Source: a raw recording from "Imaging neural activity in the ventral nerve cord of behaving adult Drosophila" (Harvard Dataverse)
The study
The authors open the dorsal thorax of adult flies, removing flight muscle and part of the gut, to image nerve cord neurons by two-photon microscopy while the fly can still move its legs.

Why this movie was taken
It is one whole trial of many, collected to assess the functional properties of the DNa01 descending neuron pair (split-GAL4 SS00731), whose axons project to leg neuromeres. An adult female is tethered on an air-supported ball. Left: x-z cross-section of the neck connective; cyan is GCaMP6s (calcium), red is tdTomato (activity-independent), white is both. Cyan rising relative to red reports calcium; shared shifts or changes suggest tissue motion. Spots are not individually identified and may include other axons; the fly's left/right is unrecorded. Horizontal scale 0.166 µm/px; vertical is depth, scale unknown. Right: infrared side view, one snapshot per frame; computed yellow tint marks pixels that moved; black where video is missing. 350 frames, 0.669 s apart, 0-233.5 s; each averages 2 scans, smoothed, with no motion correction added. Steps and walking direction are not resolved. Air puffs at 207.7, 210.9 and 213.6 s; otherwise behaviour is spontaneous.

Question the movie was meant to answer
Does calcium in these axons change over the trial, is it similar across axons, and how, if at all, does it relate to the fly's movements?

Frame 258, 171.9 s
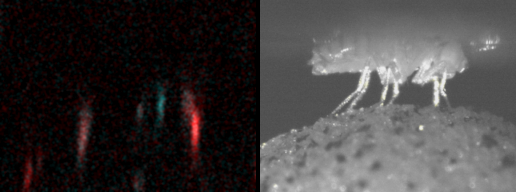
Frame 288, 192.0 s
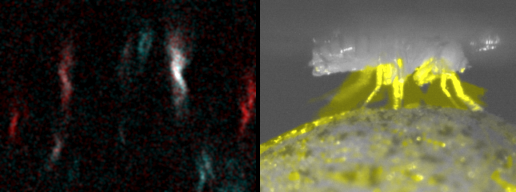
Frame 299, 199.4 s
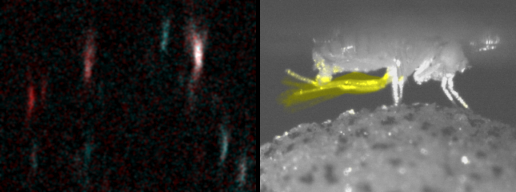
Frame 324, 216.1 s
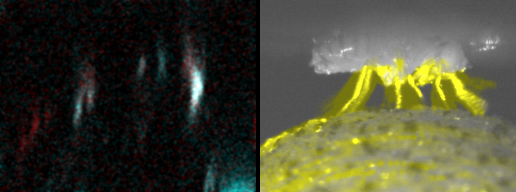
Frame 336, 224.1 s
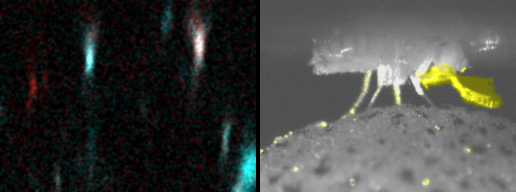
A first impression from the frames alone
One-sided recruitment that outlasts the movement by about 10 s. Seen: when vigorous leg and ball movement starts at 190.7 s, the second axon rises from its resting ratio to GCaMP balance within about 1.5 s, while the first stays tdTomato-tinged. The ball stops at 193.4 s, yet the second axon is still well above rest at 199.4–200.0 s. Other stops drain this axon with a time constant near 2 s, so sensor decay is a poor explanation. Inference: one descending neuron probably kept firing at a falling rate in a standing fly, perhaps as steering drive or persistent state that was not acted on. Prolonged calcium clearance after an unusually strong burst is the alternative.

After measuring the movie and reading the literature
One steering-neuron axon stays active after walking stops
Once, after a short burst of walking, calcium in one of two main axons labelled by a steering-neuron line stayed raised for about ten seconds while the fly stood on a nearly still ball and mostly groomed, although at almost all other stops in this fly and two others it drained within a few seconds.

First, what is missing: this is one event, in 1 of 4 movies; none of the 3 others repeats it; there is no voltage record, turn direction or confirmed axon identity; and no other stop follows so brief a bout.

DNa01 descending neurons carry steering-related signals from brain to leg circuits. The claim is that one of two labelled axons was recruited alone in a short walking bout and stayed active about 10 s after the fly stopped.

The event is there. The ball moves from 190.7 to 192.7 s and is almost still until 203.4 s. Axon 2's GCaMP/tdTomato ratio rises from 0.27 to 1.10, then falls slowly to 0.63 by 202.7 s, against a resting 0.21-0.34; axon 1 stays near rest. Red fluorescence is steady, and unsaturated pixels, three ROI widths and a red-only mask give the same curve, so averaging two scans or projection is an unlikely source. The fly is not motionless: hind legs are lifted or rubbing and the abdomen tip drops. In two other hind-leg grooming periods this axon averaged 0.26-0.30.

Of 48 axon-stops at 24 stops, 44 decay with constants of 1.6-6.6 s. The four exceptions are this event, both axons in a pause between air puffs, and one axon in a 3.3 s stop of fly 2. Here the descriptive constant is about 12 s, though a faster fall onto a raised plateau also fits. At 4.7 s this axon kept 0.67 of its starting level; 21 comparison axon-stops kept 0.03-0.48, including two with similarly high starts. At matched levels it fell about five times more slowly than 29 other samples, one of which, between air puffs, was nearly as slow. Peak calcium alone is therefore a poor explanation.

Seen: slow, one-sided GCaMP decay without walking. Inferred: continued declining firing (about 75%). Untested: that it is a steering drive; a hidden postural link, or unusual clearance after a sudden burst, is not excluded. When walking resumed the other axon rose instead, so the drive was not simply released in the same one-sided pattern.

The source paper reports weak left-right correlation and one-sided events with turning but, in passages read, not activity outlasting walking. Nearest is odour-evoked latent steering drive in DNa02 of immobile flies. What may be new is a spontaneous tail in a DNa01-line axon; my search was limited to open-access papers. Needed next: all trials of this line with ball velocities, and DNa01 recordings in standing flies.

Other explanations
1. Slow calcium clearance after an unusual burst (about 10%). For: steep rise to near this axon's maximum after long rest; no matched brief bout exists. Against: equal peaks drained fast; slower even at matched level.
2. Activity tied to posture or grooming during the stop (about 10%). For: hind legs lifted or grooming and abdomen tip lowered in much of the window. Against: in two other hind-leg grooming periods the same axon averaged 0.30 (about 146-155 s) and 0.26 (about 181-187 s), maximum 0.38. A one-sided postural effect hidden from the side camera remains possible.
3. Continued weak walking or ball rotation (about 3%). Against: near-still ball, legs standing or grooming.
4. Motion, depth, saturation, averaging of two scans or a neighbouring process (about 2%). Against: steady tdTomato, three ROI widths and a red-only mask agree.
5. An unrecorded stimulus near 190 s: a possible cause of the drive, not an alternative to it; the first recorded puff is at 207.7 s.

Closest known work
Nearest: PMC12279373 (opened, passages). DNa02 keeps responding to one-sided odour in stopped flies ('latent steering drives during immobility', Fig. 6); DNa01 predicts low-gain steering and responds asymmetrically to odour. Same: one-sided steering-neuron signal without walking. Different: DNa02, stimulus-evoked, and DNa02 hyperpolarises at stops. Left as new: one spontaneous tail of about 10 s in a DNa01-line axon with no recorded stimulus.
PMC6197219 (opened, passages): source paper; one-sided DNa01 events go with turning. Persistence not found in passages read.
PMC12778575 (opened, passages): DNa01 right-left calcium difference correlates with rotational velocity; walking and not-walking means compared. No persistent tail found in those passages.
PMC9605690 (opened, passages): DN population imaging; most DNs encode walking, few rest. Not this event.
PMC4917559 (opened, passages): review of silkmoth LAL 'flip-flop' descending neurons, pheromone-evoked persistent firing linked to turning. Other species, odour-triggered.

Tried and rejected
Saturation, tdTomato loss, depth shift, ROI width and brightness-dependent mask, continued ball motion, and peak height as sole cause: each measured and not sufficient. Grooming alone: two other hind-leg grooming periods lack the signal. Ball registration failed on a software argument and was redone. Went against or limits the reading: 0 of 3 other movies repeat it; a plateau fit does as well as a single slow constant; slow drain also occurs between air puffs at f313, in both axons; one matched-level slope is almost as shallow; no comparison bout is as brief. Frames 1-3 flagged as 'still' in a check reflect the first frames, where earlier movement is unknown, and were discounted.

